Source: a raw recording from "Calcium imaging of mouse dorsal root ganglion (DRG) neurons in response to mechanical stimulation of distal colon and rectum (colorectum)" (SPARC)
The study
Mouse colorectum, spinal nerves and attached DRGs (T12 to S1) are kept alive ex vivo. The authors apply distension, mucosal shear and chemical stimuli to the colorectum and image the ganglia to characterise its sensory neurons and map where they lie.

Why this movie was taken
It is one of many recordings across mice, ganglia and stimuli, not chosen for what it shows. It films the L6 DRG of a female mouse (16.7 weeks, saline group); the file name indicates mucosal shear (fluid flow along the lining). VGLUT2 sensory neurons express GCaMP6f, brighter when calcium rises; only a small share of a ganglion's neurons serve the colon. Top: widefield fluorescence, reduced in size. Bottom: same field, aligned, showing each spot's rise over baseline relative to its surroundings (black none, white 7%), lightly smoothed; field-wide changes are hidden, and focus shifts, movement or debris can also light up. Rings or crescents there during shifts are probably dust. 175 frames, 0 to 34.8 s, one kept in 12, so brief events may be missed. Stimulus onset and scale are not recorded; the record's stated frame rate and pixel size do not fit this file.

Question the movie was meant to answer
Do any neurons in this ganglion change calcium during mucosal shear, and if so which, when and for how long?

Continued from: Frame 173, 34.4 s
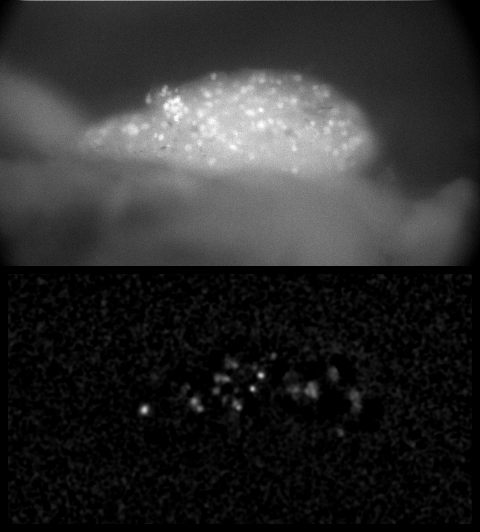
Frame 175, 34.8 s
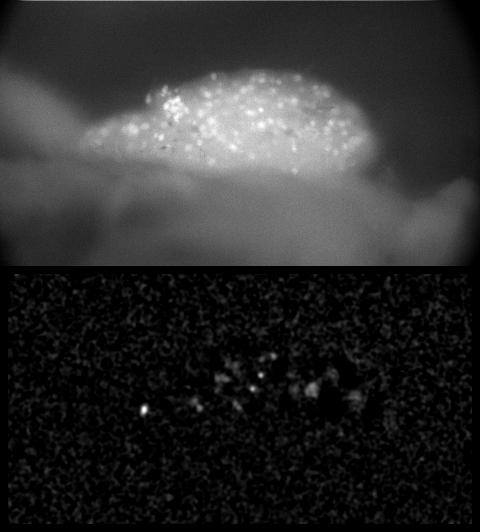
No neuron starts a new transient in these last 0.4 s. The mid-ganglion soma that brightened at about 33.4 s holds its calcium, about 10% above rest, so its decay is not recorded. The background looks grainier, probably because smoothing has fewer frames to average at the end of the film, and the apparent dimming of several faint spots should not be read as clearance.

The tapering-side spot keeps strengthening, to about 12% above rest, and holds the same outline and place as it does so. Calcium filling a soma would do this, so a neuron beginning to fire is now more likely than displaced tissue, although dust is not excluded.

The recording therefore ends with sparse but widespread activity rather than one or two responders. The steep burst near 12 s and the tonic response low in mid-ganglion are complete. Another soma just above mid-ganglion gives a slow response that peaks near 24.4 s, and the neuron that began strongest fires in repeated bouts up to about 15 s. Such staggered activity would suit colorectal afferents of different kinds, but spontaneous firing fits equally well without the shear onset.

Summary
L6 sensory neurons send one axon branch to peripheral tissue and another to the spinal cord. Spikes invading the soma admit calcium through voltage-gated channels, and GCaMP6f brightens until pumps and buffers restore the resting level.

At 0.0 s several somata were already raised. The strongest, in mid-ganglion, then fired in bouts, peaking again near 2.4, 3.6, 10.0 and 14.6 s. An upper soma rose by 1.4 s, decayed over about 8 s and jumped again at 11.8 s. Almost with it, another mid-ganglion neuron rose steeply to saturation by 12.0 s. Its unsaturated rim peaked near 13.0 s, and it had nearly recovered by 18.4 s, with small rebounds up to 26.8 s. A lower mid-ganglion neuron held a plateau from about 6 to 21 s and rose again after 29 s. Two slow responses followed: one soma climbed from about 15 s, peaked at 24.4 s and stayed partly raised; another, low in mid-ganglion, rose from 17.6 s, held a plateau to about 25 s and fell in steps by about 32 s. The whole ganglion drifted by no more than about 5% of a soma's width, far too little to make these changes; haze and streaks may be debris or cells out of focus.

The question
Partly answered. At least half a dozen neurons changed calcium, at staggered times and for about 2 to 15 s. The steep one was raised from about 12.0 to 18.4 s and is still visible at 16.6 s; the low, slow one from 17.6 to about 32 s, and is bright at 26.2 s. Two sources brightening after 33 s were cut off by the end. The movie cannot show that shear caused any of them: its onset is unrecorded and there is no unstimulated control. A distension recording of the same ganglion in nearly the same plane helps a little. Of twelve active sites compared, eight were active there too, including the first neuron and both slow ones; four, including the steep responder and the upper soma, stayed flat. Brief events may have been missed, field-wide changes are hidden, and saturation conceals the steep neuron's peak.

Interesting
1. The steep responder and the upper soma rose within half a second of each other near 11.5 to 12 s, and neither was active in the distension recording. They might be mucosal afferents, a class that answers shear but not distension and made up 29% of L6 colorectal afferents in earlier work (PMC6513768). Low to moderate confidence: the upper soma was already raised at 0.0 s, and rises across the ganglion are no more synchronous than chance. Timed, repeated shear and distension on the same plane would test it.

2. Several neurons fire in repeated bouts, and many are active under both stimuli. They could be muscular-mucosal afferents, which answer both, or spontaneously active cells; in living control mice about 10% of L4 ganglion neurons were spontaneously active (PMC11017743). Moderate confidence in the repetition, low in the cause. A long unstimulated recording, then lidocaine on the nerve, would separate these.

3. The slow climbs take seconds, whereas the earlier study counted rises of 3% within 0.2 s and saw recovery in 1 to 2 s (PMC6513768). Summed low-rate spiking could explain them, as could slower calcium release or buffering. Low confidence. Single-axon recording with imaging at the full frame rate would show which.

4. The very bright soma cluster near the tapering end shows no clear transient, but part of it is saturated, so a rise there could be missed. It may have more sensor, high resting calcium or cell damage. Lower exposure, a viability dye and brief high potassium could distinguish these.

